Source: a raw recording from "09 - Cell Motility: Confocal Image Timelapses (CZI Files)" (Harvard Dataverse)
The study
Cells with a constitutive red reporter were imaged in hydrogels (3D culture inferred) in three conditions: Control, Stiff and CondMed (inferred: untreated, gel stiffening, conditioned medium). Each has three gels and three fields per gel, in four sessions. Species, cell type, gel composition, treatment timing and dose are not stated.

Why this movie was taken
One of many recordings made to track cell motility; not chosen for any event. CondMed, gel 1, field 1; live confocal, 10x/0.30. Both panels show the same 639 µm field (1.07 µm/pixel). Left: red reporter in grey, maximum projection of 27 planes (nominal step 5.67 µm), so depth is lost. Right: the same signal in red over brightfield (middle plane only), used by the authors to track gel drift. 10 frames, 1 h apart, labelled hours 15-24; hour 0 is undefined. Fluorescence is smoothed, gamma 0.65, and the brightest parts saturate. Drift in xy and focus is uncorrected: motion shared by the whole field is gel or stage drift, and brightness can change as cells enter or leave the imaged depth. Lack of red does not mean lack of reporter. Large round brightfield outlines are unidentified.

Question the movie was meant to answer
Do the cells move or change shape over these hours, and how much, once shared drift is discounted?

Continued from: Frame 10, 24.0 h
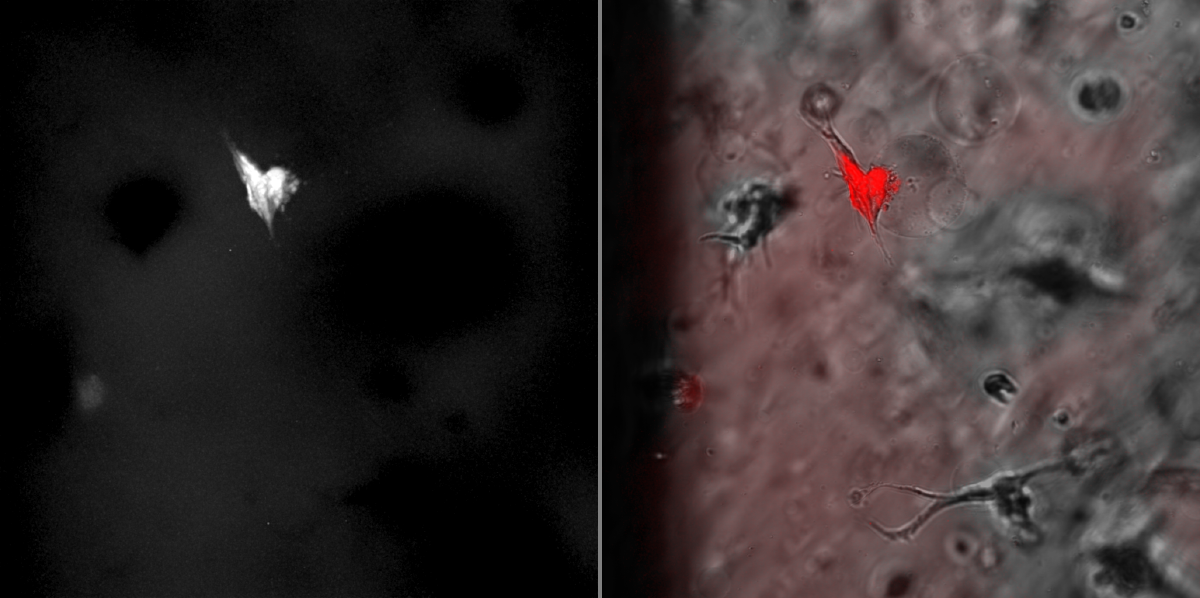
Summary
The cells appear to sit in a 3D gel, where protrusions and adhesions hold them in place, and actomyosin contraction can pull in an end that loses its grip. From 15 to 24 h, the spindle cell reshapes around a nearly stationary body. One fork arm extends at 16 h, the tapered end withdraws about 20 µm at 18 h, and a thin process regains the old tip position from 19 h and persists. One fork arm shortens by about 30 µm at 20 h, partly returns at 21 h and shortens again at 23 h, with focus making some steps uncertain. Over the whole movie, reporter-rich cytoplasm goes from a forked spindle about 190 µm long to a shorter, broader, heart-shaped body of roughly 110-130 µm, while thin processes still reach beyond it. Contraction or cytoplasmic return would probably explain this. The upper dark cell puts out and withdraws a projection and ends nearly round. The lower branched cell keeps its arms. The small rounded cell shows reporter only until about 17 h and becomes cleft and lopsided from about 20 h. The long-armed cell may reshape, but blur obscures it.

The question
This movie answers the question partly. The spindle cell clearly changes shape: the bright part of its body goes from about 2.6 to 1.4 times as long as wide, mostly between 16 and 21 h, and the brightfield outline broadens with it. Its individual processes change by roughly 5-30 µm per hour, although focus makes the smaller changes unreliable. No cell shows clear net travel once shared drift is discounted; the spindle body stays within about 5-8 µm of gel landmarks in the same focus. Blurred objects at other depths slide by up to 15-30 µm against the in-focus gel, some one way and some the other. The gel probably shears through its depth, so displacement of the long-armed cell cannot be read, and movement in depth could be missed. The lower branched cell shows little shape change. With so few trackable cells here, the movie cannot show whether conditioned medium affects motility.

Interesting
1. The spindle cell's cytoplasm compacts while thin processes remain. It may be contracting away from long, still-attached tethers, or switching to fine probing protrusions. A spindle cell in one control field keeps its reporter shape under the same changes in haze, so the imaging changes need not produce this. Confidence is moderate; saturation and focus limit it. Actin and membrane reporters with 3D imaging, plus myosin inhibition, would test this.

2. Visible reporter here does not simply follow the cells. The lower branched cell and the small rounded cell fade to nothing by about 19 h with their outlines intact, while a granular cell at the field margin lights up from 20 h, only on the side where the haze lies. In another field of this gel, a spindle cell's visible reporter shrinks from about 150 µm to a central spot and then vanishes, although its outline stays long. The haze dips near 18-20 h and then rises in control and stiffened gels too. Shifts in imaged depth or light path are therefore more likely than matching changes in expression, though death or leakage in single cells is not excluded. Confidence is moderate. Unscaled stacks and a viability dye would help.

3. The spindle cell's granular lobe faces the large round outline, with buds and nearby reporter-positive specks. One bud stays at the same corner from 20 h, and none is seen to detach. The cell could hold stabilised blebs, carry attached vesicles or grip an interface. Confidence is low, because specks are already present at 15 h. Faster, higher-resolution membrane imaging and identification of the round structure would test this.

